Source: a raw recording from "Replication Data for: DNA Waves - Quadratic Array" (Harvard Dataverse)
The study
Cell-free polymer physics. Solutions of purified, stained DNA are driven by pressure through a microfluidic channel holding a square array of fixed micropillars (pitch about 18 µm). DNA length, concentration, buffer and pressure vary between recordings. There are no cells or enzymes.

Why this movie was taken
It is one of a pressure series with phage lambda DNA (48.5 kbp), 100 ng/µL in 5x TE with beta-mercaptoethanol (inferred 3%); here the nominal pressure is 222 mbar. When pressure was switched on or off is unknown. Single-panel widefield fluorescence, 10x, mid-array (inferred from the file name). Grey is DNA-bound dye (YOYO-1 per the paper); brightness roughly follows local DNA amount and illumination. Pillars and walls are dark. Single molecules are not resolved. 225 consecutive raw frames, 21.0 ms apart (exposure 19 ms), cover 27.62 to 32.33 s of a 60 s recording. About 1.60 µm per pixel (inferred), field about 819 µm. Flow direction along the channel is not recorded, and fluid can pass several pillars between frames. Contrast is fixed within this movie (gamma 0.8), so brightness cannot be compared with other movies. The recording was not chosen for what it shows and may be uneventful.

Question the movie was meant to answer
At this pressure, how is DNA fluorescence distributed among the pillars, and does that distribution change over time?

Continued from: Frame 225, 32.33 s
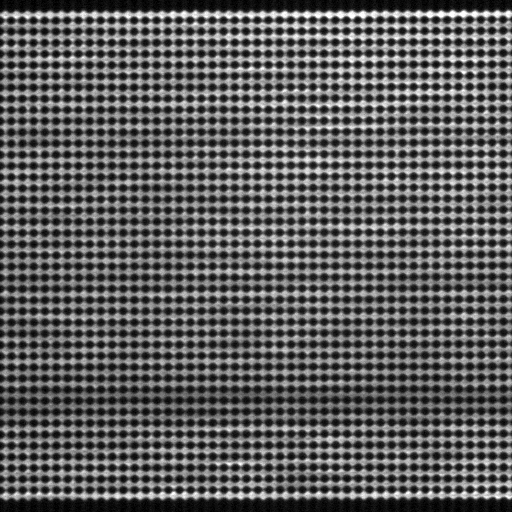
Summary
A solution of lambda DNA, at or just above the concentration where coils overlap, is driven through fixed pillars. DNA-rich and DNA-poor stretches move left to right at about 1.6 mm/s on average, but not evenly: about 1.8 mm/s in the lanes just inside one wall, 1.5 mm/s at mid-channel, 1.4 mm/s inside a DNA-poor band, and 1.6 to 1.7 mm/s between that band and its nearer wall. DNA passes a pillar about every 12 ms, shorter than the roughly 0.1 s relaxation known for dilute lambda coils, so molecules probably have little time to recoil, although their shapes are not resolved.

From 27.62 to 32.33 s, the DNA in view was replaced about nine times, while its lane-wise distribution held. Streaks kept to their lanes but generally spread along the flow, from about four pillars to seven in 0.1 s, probably because lane-centre DNA outran DNA beside pillars. Multi-lane DNA-poor patches recurred without rhythm. The strongest entered near 31.57 s, deepened to about 15% below the local average near 31.9 s and broke up by 32.05 s, moving somewhat slower than streaks in its lanes. Near 31.80 and 32.33 s, rich streaks travelled in loose groups.

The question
The movie answers this largely. DNA fills the array, with signal strongest in lanes parallel to the walls and weaker between successive pillars, partly perhaps through pillar blur. Lanes carry thin rich streaks, some lanes are persistently richer than their neighbours, and a band near one wall has about two thirds of the brightness of the lanes beside it. Local concentrations change within tens of milliseconds as parcels pass, but the broad distribution does not: 27.62, 29.28, 30.86 and 32.33 s show the same band with different streaks. Comparison with other pressures separates the two main influences. The gentle brightening along the flow is the same at every pressure compared, so it is illumination; the dimmest lanes lie elsewhere at 622 and 800 mbar, so the band is mostly a real shortage of DNA. No organised wave is evident: multi-lane variation is no larger than at 116 mbar and does not clearly grow downstream, whereas at 2000 mbar it is more than twice as large, with oblique bands. The clip cannot show how the unevenness arose upstream, or describe start-up.

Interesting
1. The DNA-poor band is also the slowest part of the channel, and at 116 mbar dimmer lanes are slower too. Its sharpest edge faces mid-channel, and it recovers over about three lanes toward its nearer wall. Dilute fluid is less viscous and should run faster under equal drive, so extra resistance, perhaps a partial blockage that also filters DNA, is plausible. I am confident of the slow, poor lanes but not of the cause. Following the band upstream and adding tracer beads would test this.

2. One dilute patch about seven lanes wide deepened while crossing the view. Lanes of different speed bringing their dilute stretches into line could do this, as could a weak elastic fluctuation. Confidence in the deepening is moderate. Correlating lanes along the whole array, and with shorter or more dilute DNA, would show whether such patches strengthen downstream and with elasticity.

3. Some lanes stay richer than their neighbours through nine replacements, yet differ much less at higher pressures, so pillar geometry alone does not explain them. In related arrays, stripes along the flow at low flow speeds were attributed to sample concentration fluctuations and viscoelastic focusing in the inlet channels (PMC10893274). Weak mixing between lanes would preserve either. Imaging the inlet at several pressures would show where the stripes begin.

